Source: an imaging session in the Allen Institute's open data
# A thin sheet of fast cells in a visual cortex that rings after each picture

Most neurons in this column of mouse primary visual cortex answer a flashed picture slowly, firing hardest more than 150 ms after it appears. At one depth, 185 µm, many do something else. They fire within about 55 ms of the picture's arrival, or just as quickly after it disappears, and they hardly care whether it is new. Just 36 µm deeper, such cells are rare.

Once the picture has gone, nearly the whole column pauses and then fires again, although the screen is blank. This ringing follows most flashes when the mouse sits still and all but vanishes when it runs. What a neuron here does with a picture depends strongly on its depth and on the animal's movement, and much less on whether the animal is doing its task.

## The circuit and the experiment

In the textbook circuit, the thalamus drives layer 4, which drives layers 2 and 3, which in turn drive layer 5. Thalamic axons also reach deep cells directly. Here, 3,248 neurons were imaged together in eight planes, each 400 µm wide, at nominal depths from 39 to 298 µm. The mouse, a six-month-old female, carried the fast-rising calcium indicator jGCaMP8s, concentrated in the cell bodies of excitatory and inhibitory neurons alike. The two classes cannot be told apart.

Each plane was sampled about 11 times a second, and finer timings come from combining many flashes. Response sizes are percentage changes in fluorescence. "Firing" means activity inferred from that fluorescence.

For an hour, one of eight natural pictures flashed for 250 ms every 750 ms. The picture repeated until it was swapped for another, and licking after a swap earned water. "New" here means only different from the last flash. There were 4,796 flashes and 260 changes, 17 of them unscored and freely rewarded. Five minutes of blank screen came before and after, followed by ten showings of a 30-second film.

This is the stage of training that introduces natural pictures, and the mouse was able but erratic. In the first 20 minutes it caught 29 of 35 changes, but spoiled 85% of trials by licking early. It then ignored the task for five minutes before doing its best work, catching 23 of 25 changes while licking at 11% of unchanged flashes. In the last 20 minutes it caught only 6 of 112. Sustained running was slow and scarce, covering about 8% of flashes.

## Fast cells crowd into one plane

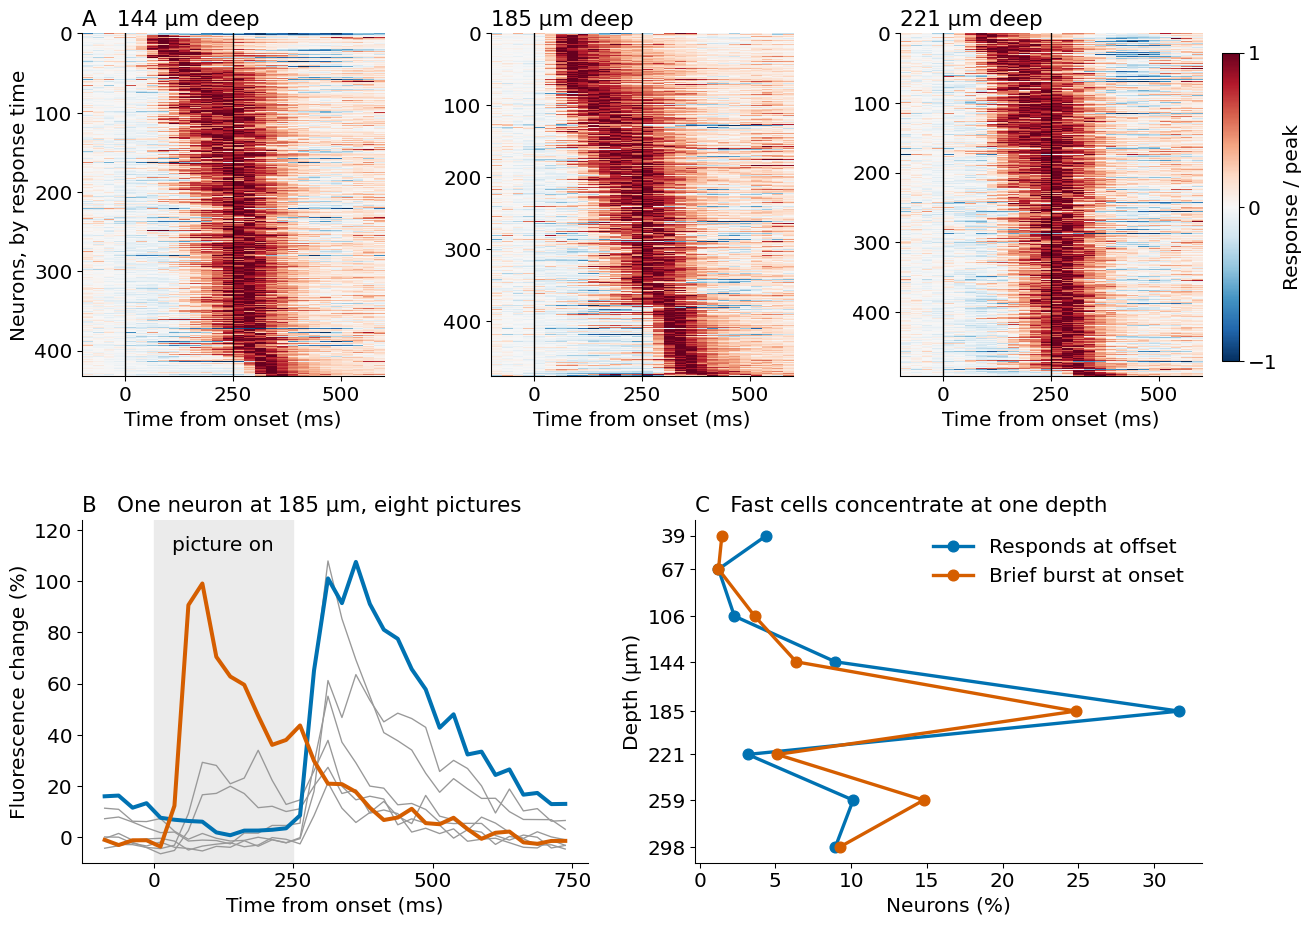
Panel A shows each responsive neuron's answer to its best picture, with the flash between the vertical lines. At 144 and 221 µm, most cells are brightest as the picture ends, because calcium accumulates; their firing peaks earlier, at about 180 ms. At 185 µm two further groups stand out, one at the start of the flash and one just after its end.

Of the 556 neurons at 185 µm, 32% responded to the disappearance of at least one picture, typically with a 30% rise in fluorescence. Only 9% did so in the plane above, 3% in the plane below, and 1–4% in the top three planes (C). Brief bursts at picture onset were concentrated in the same way: 25% of cells, against 6% above and 5% below. Both kinds of response reached half height about 55 ms after the screen changed. The typical cell at other depths took about 155 ms. A second, smaller concentration lay in the two deepest planes. At 259 µm, 15% of cells gave onset bursts and 10% responded at offset.

Onset and offset responses largely belonged to the same neurons, but to different pictures. Of the 138 cells with onset bursts at 185 µm, 94 also responded at offset. The cell in panel B fires when one picture arrives and when others leave. About four in five such cells leaned toward opposite preferences at onset and offset (median correlation −0.2 to −0.4, depending on the allowance for lingering calcium). The picture whose departure drove a cell best evoked, on arrival, only a third as much firing as the other pictures.

The fast cells were scattered across the whole field. Their offset responses were present early and late in the hour, during running and rest, and with or without correction for the glow of surrounding tissue. Scrambled flash times produced no offset cells. Nor does sampling time explain them, because the 144 µm plane was imaged at the same instants.

These cells probably receive direct thalamic input. To a neuron that detects local brightening or darkening, removing a picture is as much an event as showing one. A picture that darkens a spot on arrival brightens it on leaving, so such a detector should prefer different pictures at the two moments, as most of these cells did.

The puzzle is their depth, since layer 4 is usually placed at 300 µm or deeper. Yet the anatomy also looks shifted upward. Cell bodies were small and crowded from 106 to 221 µm, about 10.7 µm across, and larger and fewer in the two deepest planes, about 12.5 µm. My guess is that 185 µm is layer 4 and the deepest planes are layer 5, in cortex that is thin, compressed by the window or measured from a misjudged surface. No layer marker was available to test this.

## The column pauses and rebounds, unless the mouse runs

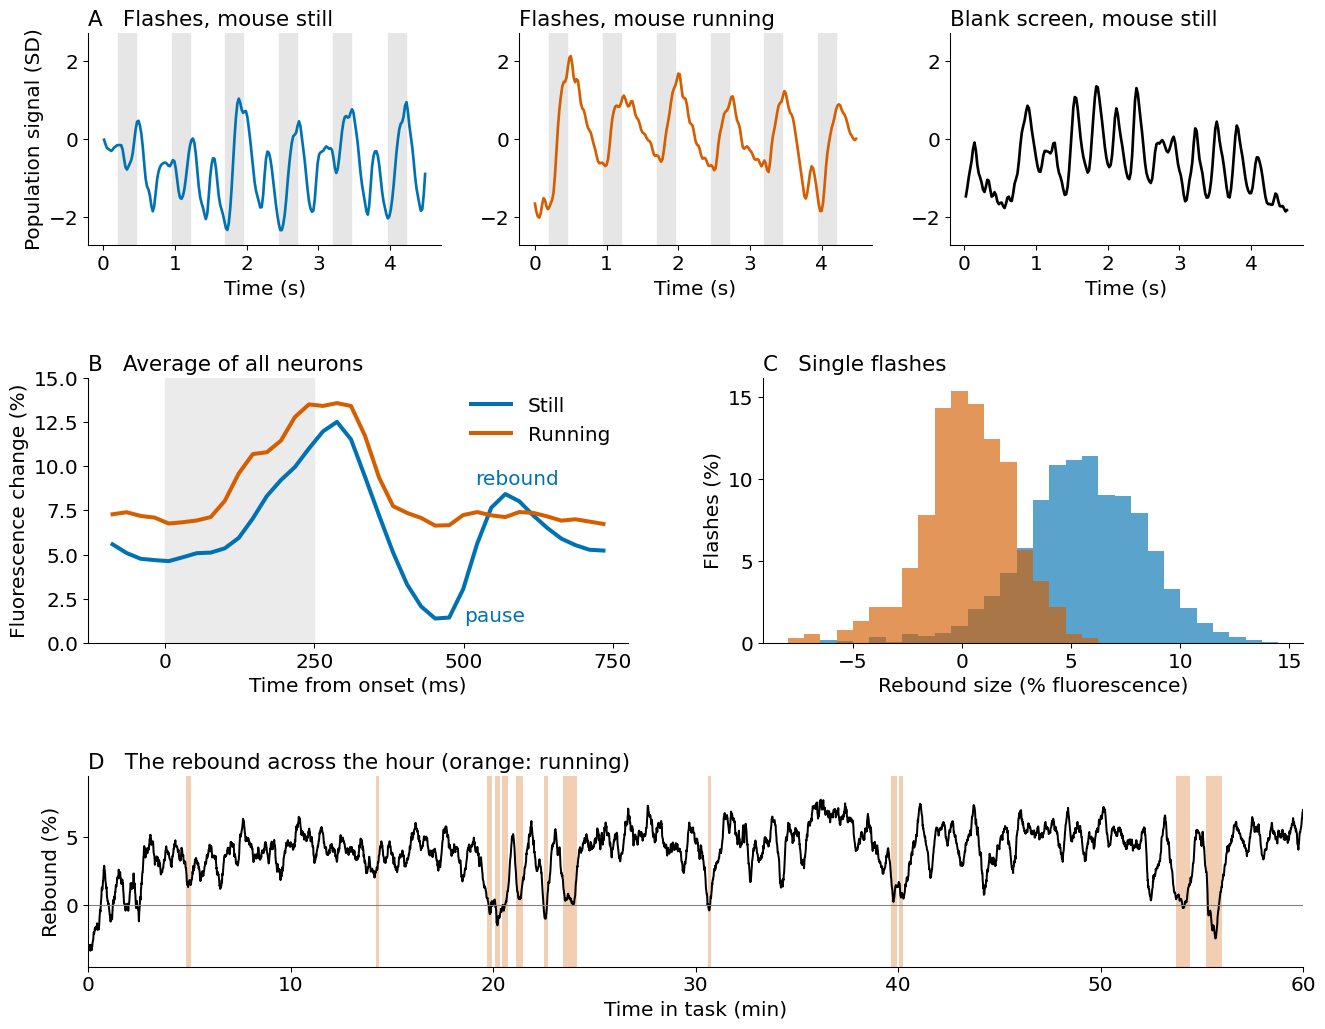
In the still mouse, each flash produced two waves of activity (A, B). After the first, firing fell to about 14% of its level on a steady blank screen. The pause reached every depth, and fluorescence was lowest 200 ms after the picture ended. A rebound then peaked 320 ms after the picture ended.

From trough to peak the rebound averaged 5.5% across all neurons, and fluorescence rose over this interval in 89% of cells. Most of that rise was recovery from the pause. Firing overshot to 1.3 times its blank-screen level, against 2.2 times during the picture. The rebound was not a replay of the picture: a cell's preferences during it were nearly unrelated to its preferences during the flash (median correlation 0.07).

Sustained running left the picture response in place but cut the rebound to 0.2%, mainly by filling in the pause. Slighter movements only halved it. A clear rebound, above 2.5%, followed 88% of flashes during stillness and 12% during running (C). It shrank for all eight pictures and in all ten sustained running bouts (D). Brain motion is an unlikely cause, since the effect was largest when the animal moved least.

The rebound does not mark loss of interest in the task. During stillness it was 5.2% in the periods when the mouse worked and 5.4% after it had quit. But stillness was not sufficient either. The rebound was nearly absent for the first half minute of the task, even in the few quiet moments, and took about three minutes to establish itself.

The column could also ring without flashes. Ten minutes of blank screen held only four brief bouts, all within one 15-second stretch near the start of the recording. Their cycle of 280 ms was about the length of one pause and rebound. During the film, a similar rhythm with a 340 ms cycle filled 21% of still time and none of the running time.

Other work describes a 3–5 Hz rhythm in mouse visual cortex that can be evoked by stimuli, reduces responsiveness and has been tied to the thalamus (Einstein and colleagues, 2017; Nestvogel and McCormick, 2022), although its origin is debated. The pause and rebound are probably one cycle of it. On the thalamic reading, cells there are inhibited together and then escape together, while the arousal that accompanies running keeps them too depolarised to do so. Familiar stimuli are known to promote a related 5 Hz rhythm (Gao and colleagues, 2021). The build-up seen here could therefore reflect either repetition or the mouse settling down.

## Slow cells, especially superficial ones, signal that a picture is new

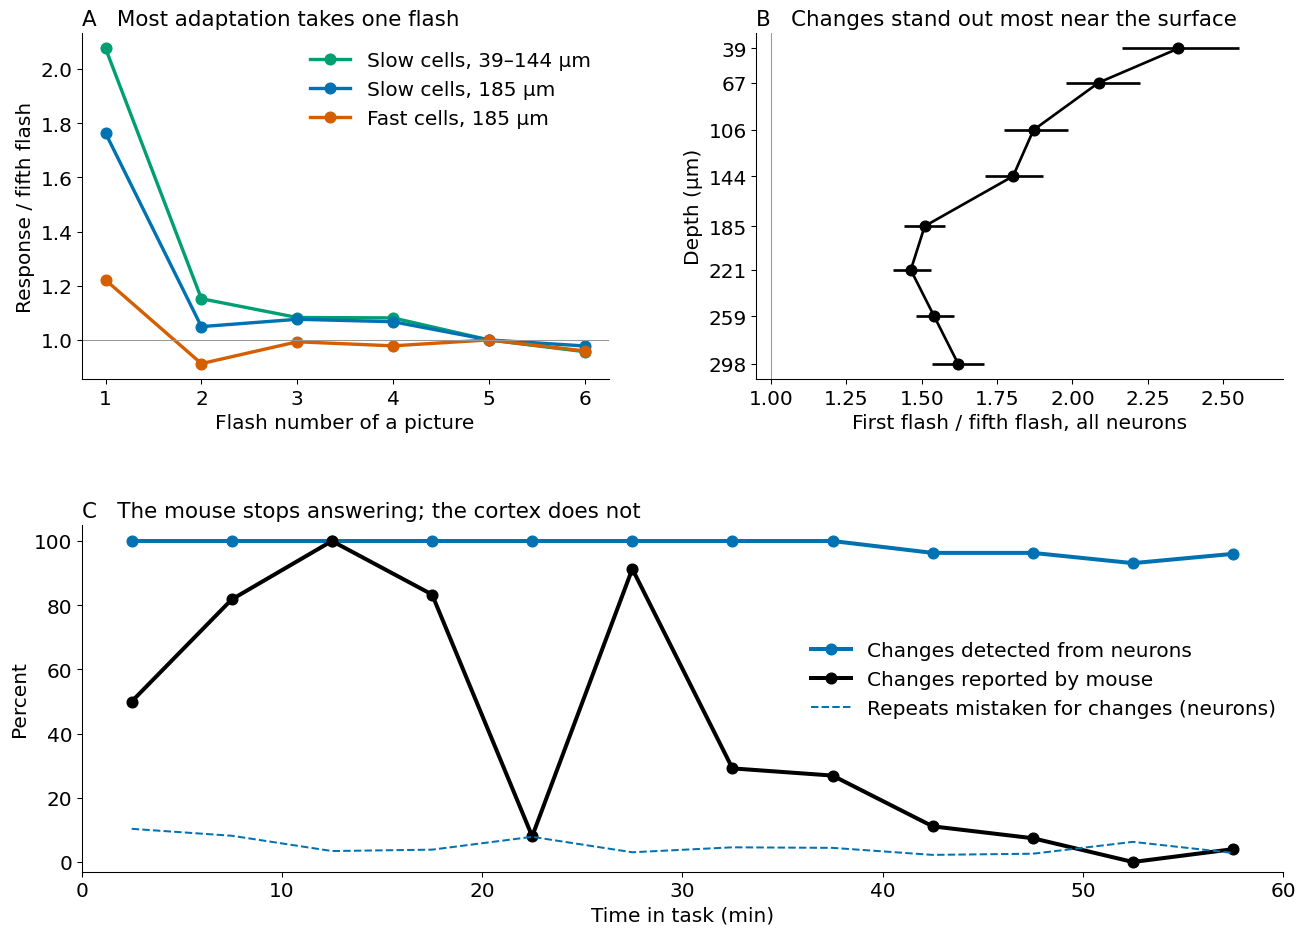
The column fired 1.64 times as much to the first flash of a picture as to the fifth. By the second flash the ratio was already 1.07. Such adaptation is standard in this task, but it was shared out unevenly (A).

At 185 µm, fast cells, meaning those whose response was larger early in the flash than late, responded only 1.2 times as strongly to the first flash of their best picture. Offset responses showed little or no advantage for the first flash. Slow cells in the very same plane responded 1.8 times as strongly, and slow cells in the planes above 2.1 times. Across the population, responses to new and repeated pictures began together and had separated by about 90 ms.

Taking all neurons and pictures, the advantage of a new picture grew toward the surface (B). It was about 1.5 between 185 and 259 µm, 1.8 at 144 µm, 2.1 at 67 µm and 2.35 among the sparse cells at 39 µm. A change added a similar amount of firing at most depths, but superficial cells answered repeats more weakly. The gradient remained when the mouse sat still and ignored the change, so it requires neither licking nor reward.

The earliest signal thus mostly reports that the screen has changed from grey to picture or back. The emphasis on a different picture is added afterwards. A likely mechanism is depression of the synapses that carry the fast signal onward: those used by one picture are still weak 750 ms later, while another picture finds fresh ones. Picture-specific inhibition or feedback from higher areas could give the same result.

## The cortex keeps detecting changes that the mouse ignores

The mouse reported only 72 of 243 scored changes, but its visual cortex registered nearly all of them (panel C above). Activity in the first 250 ms of a flash, before the typical lick at 430 ms, distinguished changes from repeats on trials not used to build the readout. At a threshold that mistook 5% of repeats for changes, the neurons flagged every change the mouse caught and 97% of those it missed. They flagged only 7% of the repeats at which it mistakenly began licking.

Caught changes did evoke 32% more firing than changes missed while sitting still. But changes missed while running evoked 40% more than those still misses, so a large response did not ensure a lick. Allowing for prior movement, picture and time in the session left an advantage of 13% for caught changes (standard error 4%). That remainder could be attention, or arousal that the running wheel does not reveal.

Most of this learner's errors therefore seem to arise beyond this patch of cortex. Its early false licks were probably impulsive and its late misses a loss of motivation.

## Preferences settle early, and running shifts them

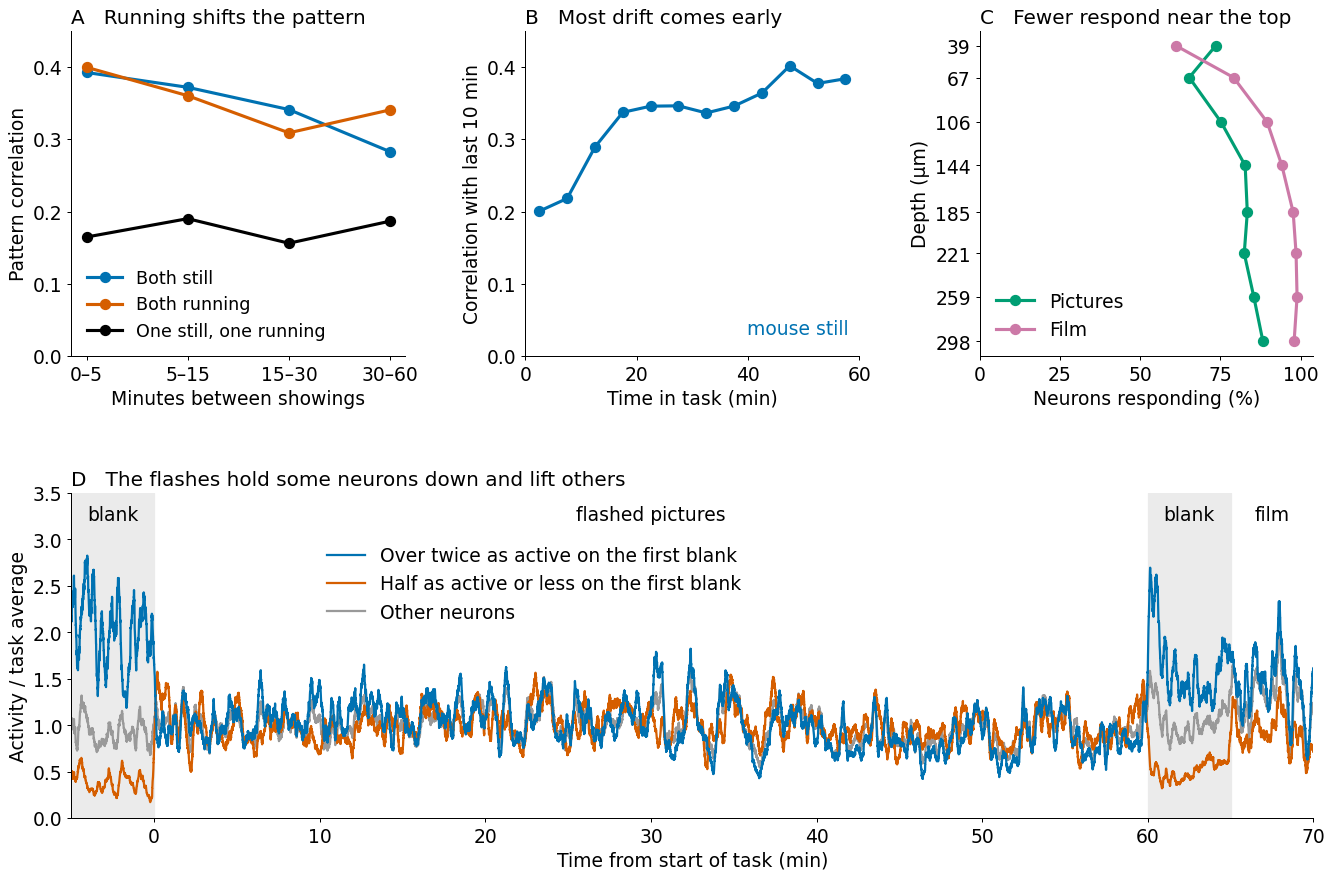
Most neurons kept their tastes through the hour. During stillness, 66% of picture-driven cells had the same favourite picture in the early and late parts of the session. Noise alone would have left 75%, judging from alternating showings. The median correlation between a cell's early and late preferences was 0.89, against a ceiling of 0.94.

The population patterns evoked by two showings of one picture correlated at 0.40 when less than five minutes apart, and at 0.27 when more than half an hour apart (A). Different pictures gave about zero. Most of this drift happened in the first quarter of an hour (B). Patterns from the last ten minutes correlated at only 0.21 with those from the first ten, but at 0.34 with those from minutes 15 to 25, close to their 0.38 with each other.

Running changed the pattern at least as much as the whole hour did. A still showing and a running showing correlated at only about 0.18, even within five minutes of each other. Two running showings more than half an hour apart correlated at 0.34, so running produced a repeatable pattern of its own. Individual cells reordered the pictures. With equal amounts of data, their preferences correlated at 0.72–0.74 within either state and 0.56 between states. A readout of 300 neurons built on still flashes named the picture correctly 94% of the time during stillness and 80% during running.

A simple change in gain cannot reorder preferences. Altered inhibition or thalamic input could, but so could a shift of gaze or a wider pupil, and eye measurements were not available. The early drift came while the mouse was restless, and may also reflect its state. The imaging planes ended within about 2 µm of where they began, and a 9% sag in overall brightness came only after the patterns had settled.

## Almost every neuron responds to something, but seldom strongly

In all, 83% of neurons responded reliably to at least one picture and 93% followed the film. The film recruited 87% of the cells that the pictures had left out. Only 70 neurons, about 2%, gave no clear response to either.

These lay near the surface, where fewer cells answered pictures or film (panel C above). They made up about a sixth of cells at 39 µm, 11% at 67 µm and 3% at 106 µm, but just 6 of the 2,336 deeper cells. They were dim and quiet, with about a third as many calcium events as other cells. Even so, activity in about four-fifths of them varied faintly with the picture, so most were weakly driven rather than blind. Responsiveness to gratings is also known to rise with depth (O'Herron and colleagues, 2020). The superficial cells may need more specific stimuli, or be driven mainly by long-range inputs. The 2% is probably an underestimate, because inactive cells are easily overlooked, especially in deep planes.

Broad participation went with sparse strong firing. A given picture raised the average activity of 17–45% of neurons, but a tenth of the neurons supplied nearly half of the firing during it. On a single repeated flash about 6% of cells rose clearly above their noise, and on a change about 10%, against 2% on a blank screen. Even its best picture drew such a response from the typical responsive cell on only one flash in six.

Calcium events of at least four times the noise occurred at a median of 12 per minute, with the middle 80% of cells between 4 and 23. A typical event raised fluorescence by 73% and lasted about 0.2 s at half height. Many are probably bursts, with single spikes often falling below threshold. Numbers make up for the unreliability: 300 randomly chosen neurons identified the picture on 95% of single flashes.

## Pictures redistribute activity more than they add to it

In the still mouse, average firing on the first blank screen was 96% of that during the task, and on the second 111%. The flashes packed roughly the same amount of activity into different moments and different cells. A fifth of the neurons fired at least twice as much during the task as on the first blank screen, and fell back to about half their task level on the second (panel D above).

Other cells lost out for the entire hour. A group of 311 neurons, about 10%, fired more than twice as much on the first blank screen as during the task. When the blank returned an hour later, 84% of them again exceeded their task level, by a median factor of 1.8 for the group against 1.0 for all other neurons. Their firing during stillness tripled in the first half minute before settling. Yet 74% responded to at least one picture.

These cells are probably held down by inhibition that the flashes recruit, and overshoot when it lifts. In other mice doing this task, inhibitory neurons that express the peptide VIP are suppressed by familiar pictures and ramp up when a flash is omitted (Garrett and colleagues, 2020). Some of the group may be VIP cells, but it is probably too large to consist only of them.

## What one session can say

The measurements come from one column in one mouse on one day, so they cannot show what learning has changed. They suggest a circuit in which a narrow band of cells promptly reports each transition on the screen, slower and more superficial cells emphasise what is new, and a rhythm set by the animal's state decides what fills the gaps. The layer identities, the thalamic origin of the rhythm and the synaptic origin of the adaptation remain inferences.

